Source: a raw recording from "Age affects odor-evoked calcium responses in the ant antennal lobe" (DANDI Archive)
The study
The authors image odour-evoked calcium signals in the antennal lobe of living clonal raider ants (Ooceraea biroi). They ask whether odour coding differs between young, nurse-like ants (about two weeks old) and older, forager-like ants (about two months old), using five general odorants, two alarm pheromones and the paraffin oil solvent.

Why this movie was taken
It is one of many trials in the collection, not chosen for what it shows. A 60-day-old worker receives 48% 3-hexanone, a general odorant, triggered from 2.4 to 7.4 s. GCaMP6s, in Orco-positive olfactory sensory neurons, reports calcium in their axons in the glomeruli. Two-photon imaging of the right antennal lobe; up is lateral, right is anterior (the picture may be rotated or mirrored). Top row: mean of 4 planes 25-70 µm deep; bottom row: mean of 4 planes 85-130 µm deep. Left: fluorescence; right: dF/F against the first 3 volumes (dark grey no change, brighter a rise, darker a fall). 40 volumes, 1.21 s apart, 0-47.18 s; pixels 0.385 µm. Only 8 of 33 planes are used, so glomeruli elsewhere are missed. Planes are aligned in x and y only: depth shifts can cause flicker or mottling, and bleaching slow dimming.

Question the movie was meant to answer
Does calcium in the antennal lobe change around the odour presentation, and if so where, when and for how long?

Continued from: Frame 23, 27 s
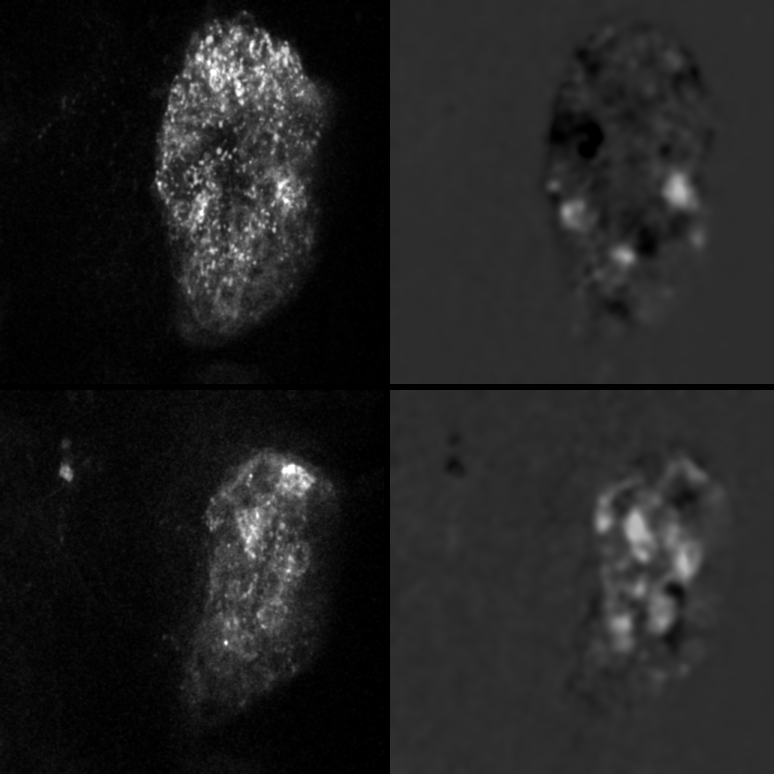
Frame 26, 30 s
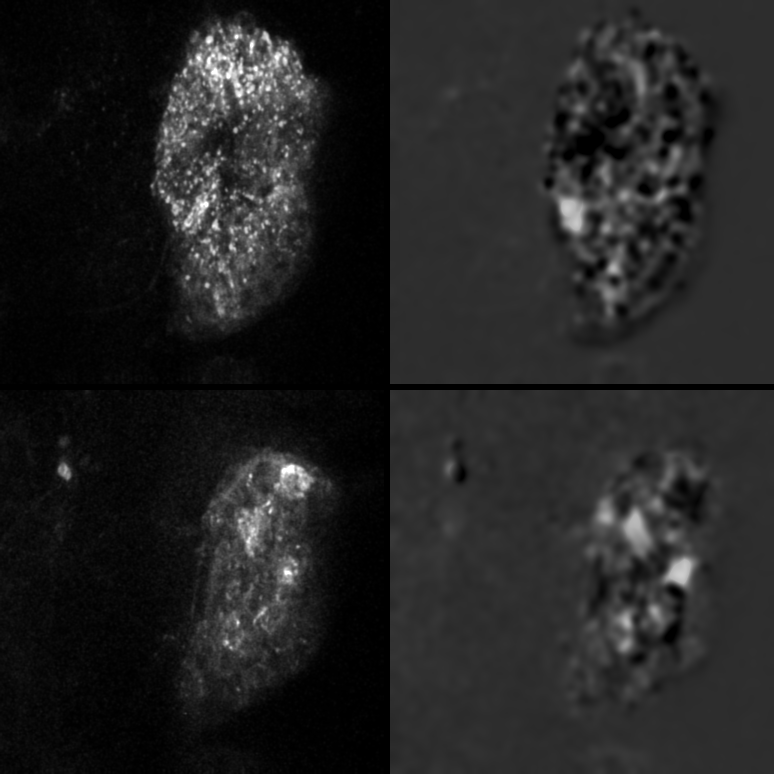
The brain jolts again at 30 s, interrupting a slow decline of sensory input about 22 s after the scheduled odour end. Before the jolt, through 29 s, GCaMP6s in the superficial anterior patch dims over two volumes and the deep central medial spot fades further, while the posterior-edge pair and the strong patch beside it hold. Calcium is probably being cleared from some terminals while others still receive input, although the medial group also shows dark edges by 29 s.

The superficial posterior-margin rise instead recovers, so its weakening at 27 s was not a lasting switch-off.

At 30 s fine rises and falls fill the superficial lobe within one volume, and the anterior patch, which survived the earlier jolts, disappears. The deep lateral-anterior glomerulus again shows its ring, the anterior-side patch becomes a compact bright spot and the medial group breaks up. A larger depth shift, probably muscular, explains these opposite changes better than simultaneous switching of inputs. The posterior-margin and anterior-side jumps therefore cannot be read as renewed firing, nor the anterior loss as clearance.

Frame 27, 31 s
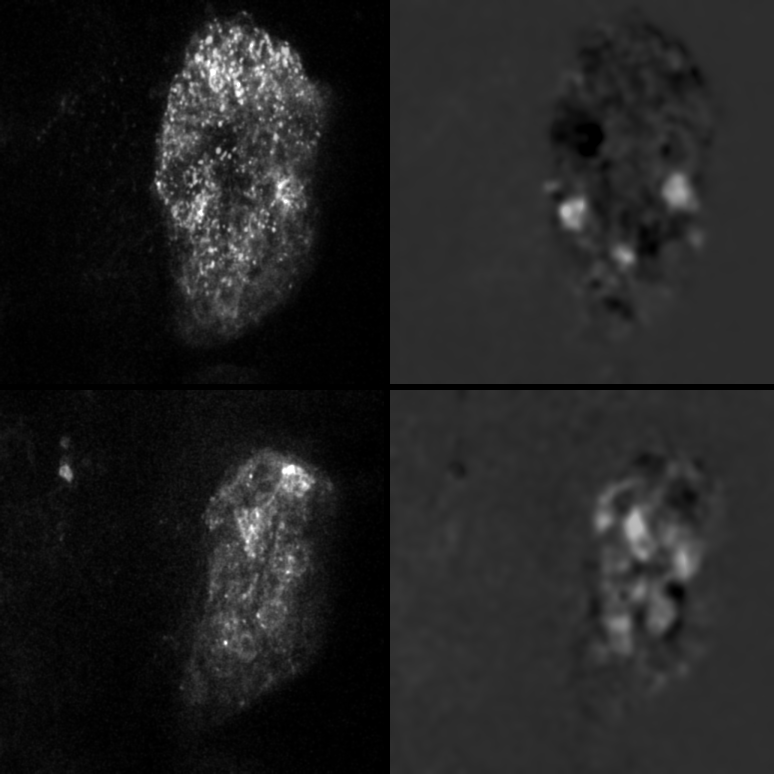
The sensory axons still hold their odour map about 24 s after the scheduled odour end, and the brain's jolt had only hidden it. The superficial mottling collapses within one volume, and the anterior patch and medial rise return. Terminals that had truly cleared their calcium would be unlikely to refill together so quickly.

The superficial posterior-margin rise stays compact and about as strong as the anterior patch now that the mottling has gone. Its strength at 30 s was therefore probably not just movement, as I suggested. Another receptor type may be receiving late input, though local displacement could still contribute. The posterior dip also persists as a compact patch.

In the deep lobe, the strong patch and posterior-edge rises remain, the anterior-side rise broadens again, and two medial rises return where rounded glomeruli show in the fluorescence. The outside cell is now better aligned, which favours real residual calcium, but dark edges beside the anterior-side and medial rises show that some offset remains.

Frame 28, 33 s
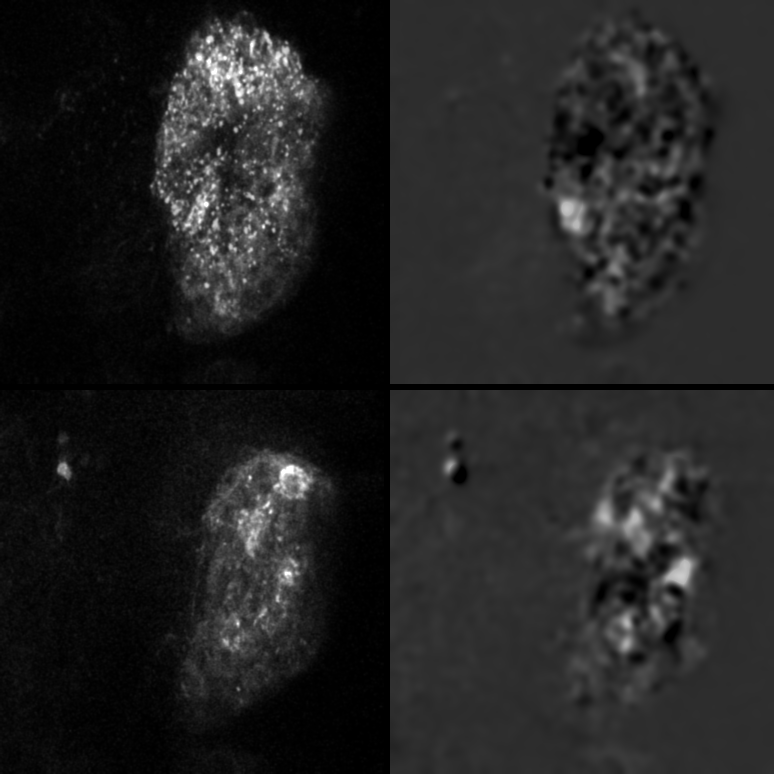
The brain jolts again about 25 s after the scheduled odour end, so this volume says little about whether sensory input is falling. The changes repeat those at 30 s: fine rises and falls fill the superficial lobe, the anterior patch vanishes, the deep lateral-anterior glomerulus shows its ring and the anterior-side patch becomes a compact bright spot. The tissue is probably being pulled to a similar depth each time. The outside cell and its small neighbour both shift posteriorly relative to the lobe, so the tissue also shears. Jolts at 13 and 16 s, then 30 and 33 s, suggest bouts of muscle contraction, perhaps feeding or body movements, though sampling every 1.2 s could miss others.

The superficial posterior-margin rise holds its place and strength through the jolt, strengthening the case for late calcium in those terminals. The posterior dip also persists within the mottling. In the deep lobe, the posterior-edge rise and a reduced strong patch remain, but the reduction cannot be read as clearance.

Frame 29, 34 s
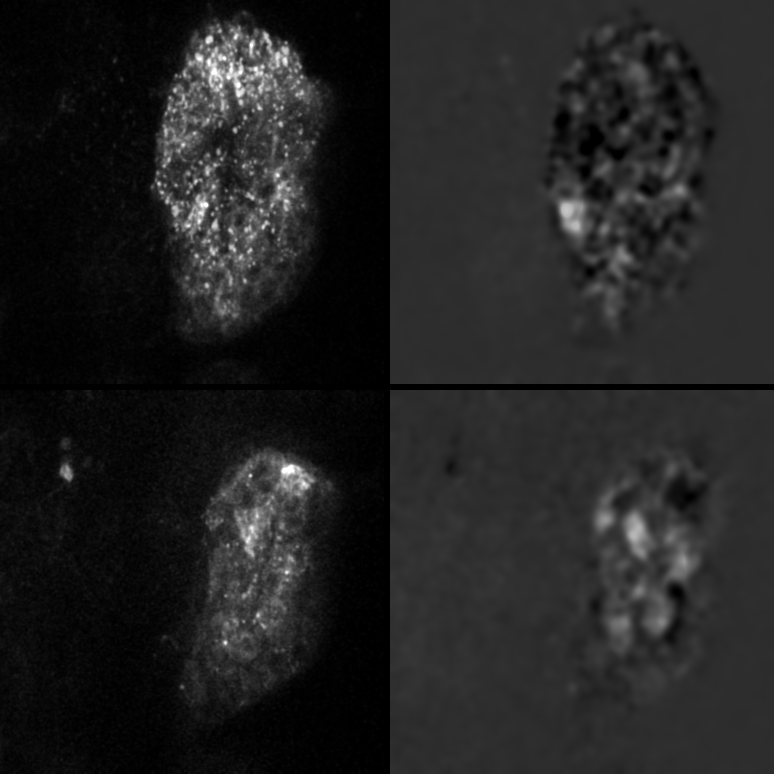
The deep sensory axons still hold raised calcium about 26 s after the scheduled odour end, now visible because the deeper tissue has settled back while the superficial tissue has not. In the deep lobe, GCaMP6s again marks the posterior-edge rise, the strong patch beside it as one smooth unit, and two rounded medial glomeruli. The anterior-side spot broadens and dims, so its sharp brightness at 33 s was mostly movement. The outside cell is nearly realigned, which favours real residual calcium. A dark area at the lateral-anterior glomerulus and a dark edge beside the anterior medial rise nevertheless point to remaining offset, although reduced firing in the former is possible.

The superficial lobe stays mottled and its anterior patch stays hidden, so this jolt outlasts one volume there, probably through tilt or shear, as at 16 s. The posterior-margin rise persists unchanged, further supporting sustained late calcium, but the anterior patch cannot be judged.

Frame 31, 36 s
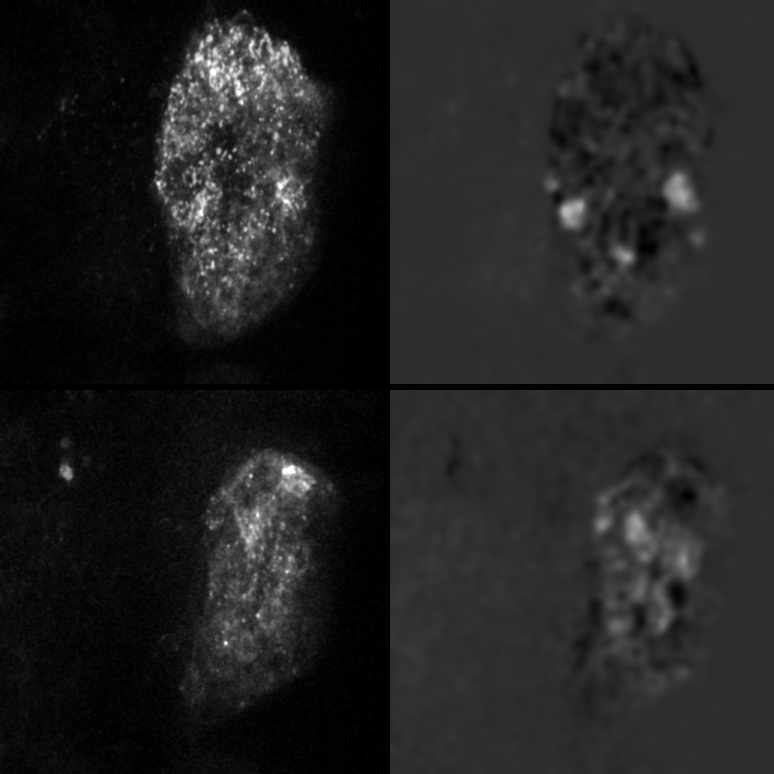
The superficial sensory axons still hold raised calcium about 29 s after the scheduled odour end, now that the tissue has settled. The mottling collapses by 35 s and GCaMP6s again marks the anterior patch strongly, with the posterior-margin rise, a smaller medial rise and two faint spots along the margins. The anterior terminals had therefore been masked at 33-34 s, not cleared. Both main patches hold over two calmer volumes, so continued firing or lingering 3-hexanone remains likely.

The compact posterior dip has faded into a broad, shallow darkening by 36 s. Any inhibition there may be lifting, but a new dark area beside the medial rise suggests the tissue has settled at a slightly different depth.

In the deep lobe, the strong patch, posterior-edge rise and anterior-side rise persist but look somewhat weaker. The rounded medial glomeruli break up among dark patches, so clearance and depth change cannot be separated there. The lateral-anterior dark area also persists.

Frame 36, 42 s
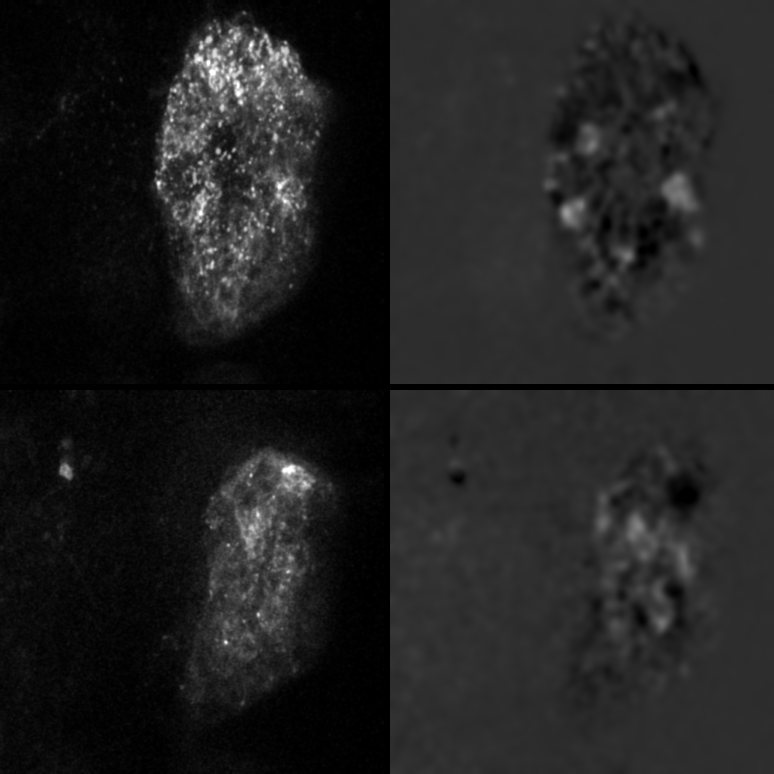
The sensory axons are still losing calcium slowly and unevenly about 35 s after the scheduled odour end. With no jolt in this interval, GCaMP6s dims gradually in the deep strong patch and posterior-edge rise, and the anterior-side rise narrows. In the superficial lobe, the posterior-margin and medial rises fade, and the anterior patch declines too. Clearance probably now exceeds entry in most of these terminals, though bleaching and slow depth drift may add to the dimming.

Against this decline, a new superficial rise appears by about 38 s and levels off by 40 s, lateral to the posterior-margin patch. It sits exactly where the posterior dip had been: terminals that were about a third below rest until 34 s are now about a quarter above it. Release from inhibition or late input to another receptor type could reverse the signal, but the dark edge beside the rise allows for displacement.

The deep lateral-anterior glomerulus meanwhile darkens into a round area below baseline. Its signal has slid down steadily since the odour peak, passing its resting level around 30 s as a whole, rather than switching with the jolts. Receptor neurons there may be firing less than at rest. However, this glomerulus has changed with depth throughout, the outside cell again shows a dark spot, and bleaching also lowers it, so reduced firing is not established.

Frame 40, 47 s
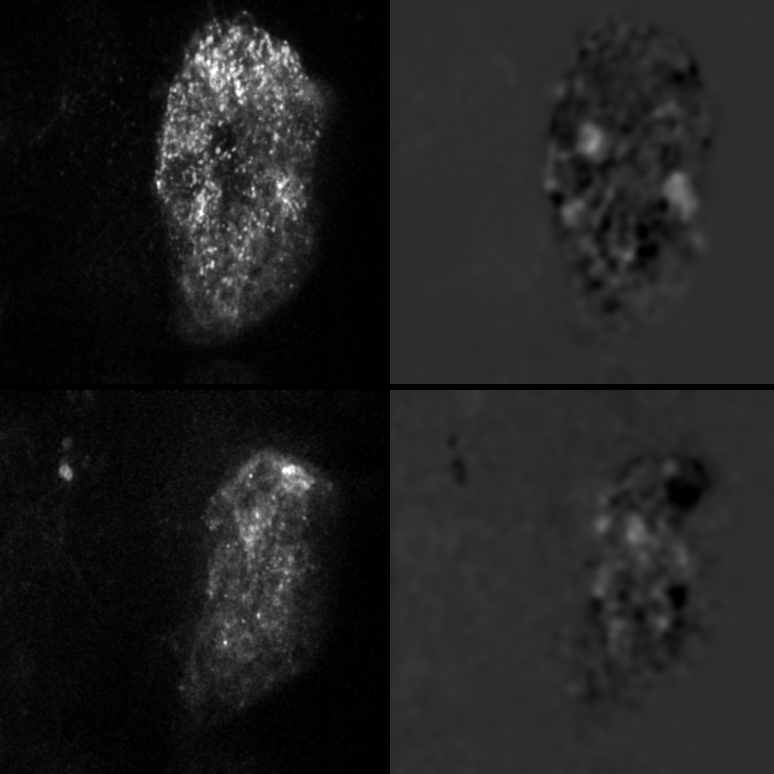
The sensory axons have not returned to rest when the recording ends, about 40 s after the scheduled odour end, but different inputs are now diverging. In the superficial lobe the anterior patch narrows at 44-45 s and recovers by 46 s as the surrounding mottling fades and returns, so that dip was probably movement. The mottling at 47 s closely resembles that at 42 s, making these two volumes a fairer comparison of depth. Between them, GCaMP6s falls by about half in the posterior-margin patch but strengthens in the newer one lateral to it, on the site of the former dip. At 44-45 s the surrounding texture closely matches that at 25-31 s, when this site was still dark, yet the site stays bright. A general depth shift is therefore a poor explanation for its reversal. Its terminals are probably being released from suppression or receiving late input, perhaps spontaneous or from another odour source rather than from 3-hexanone, though a very local displacement remains possible.

In the deep lobe, the strong patch and the posterior-edge and anterior-side rises continue to fade without vanishing, consistent with slow clearance plus some bleaching. The lateral-anterior dark area deepens slightly while the outside cell's dark spot weakens, so reduced firing there is a little more plausible, but local drift and bleaching are not excluded.

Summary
Olfactory sensory neurons turn odour binding into spikes. Calcium then enters their antennal-lobe terminals, so GCaMP6s there reports glomerular input. The lobe was at rest at 0 s. Tissue movement dominated at 4 s, and weak deep rises appeared at 5 s. By 6-8 s, 3-hexanone had activated roughly half a dozen or more deep glomerulus-sized patches and a few superficial ones, led by an anterior patch. Calcium peaked at about 10-11 s, 2-3 s after the scheduled odour end at 7.4 s, and then declined slowly; most of the main deep patches reached half their peak between about 18 and 25 s. A superficial posterior-margin patch, at rest through the odour, appeared at 17 s and was strongest around 30-34 s. The brain jolted at 4, 13, 16, 30 and 33-34 s, but the map mostly returned each time, so those interruptions were largely mechanical. At 47 s the deep rises are weak, and the superficial anterior patch is clear at about a third of its peak. Weakly responding tissue dimmed by only about 6-11% over the recording, so bleaching and drift cannot explain most of the fall.

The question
Largely answered. Calcium input does change around the odour: several compact deep patches and the superficial anterior patch rise together at 6-8 s, and recur between jolts (15, 17 and 31 s). The onset is visible by about 5 s and clear by 6 s, 2.4-3.6 s after the trigger. In a second 3-hexanone trial from the same ant, much the same deep map and anterior patch appear with similar timing, while propionic acid in this ant gives a different map, led by the lateral-anterior glomerulus. The main map is therefore probably odour-specific. The deep responses fade gradually, but some rises last until 47 s, about 40 s after the scheduled end. The exact duration, the apparent decreases and the later rises are uncertain, because tissue moves in depth (4, 13, 33 s). No solvent trial was compared, so an effect of the puff itself is not excluded for every rise, and one ant cannot compare young with old. Only 8 planes were used, so the full map is unknown.

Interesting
1. The superficial posterior dip (8, 17 and 33 s) becomes a rise at the same place by 38 s. Terminals there may be suppressed and then rebound. The surrounding texture at 44-45 s matches that at 25-31 s, so a general depth shift does not readily explain the reversal. But dimming had begun by 2-5 s, before the main odour response, the second 3-hexanone trial shows at most a weak, variable dip and no later rise, and a similar dip occurs with propionic acid. Confidence that 3-hexanone causes it is therefore low. Repeat trials with a calcium-insensitive red marker, paraffin oil and GABA-receptor blockers would test this.

2. Terminal calcium far outlasts the pulse, and through 31 s the calm volumes keep nearly the same deep map as at the peak. In fly receptor axons, by contrast, the odour pattern breaks down at odour offset and a different one follows (PMC5960692). Lingering odour, sustained receptor firing or slow calcium clearance could explain the persistence. I am confident of the persistence, which the second trial repeats, but not of its cause. A photoionisation detector at the antenna, with recordings from antennal neurons, would separate these.

3. The superficial posterior-margin patch is absent until 16 s, strong at 33 s and fading at 47 s, out of step with the anterior patch. It does not appear in the second 3-hexanone trial, so spontaneous input or local displacement is more likely than a receptor type with delayed firing. Confidence is low to moderate. Repeated odour and blank trials, registered in three dimensions, would show whether its delay is ever locked to odour.

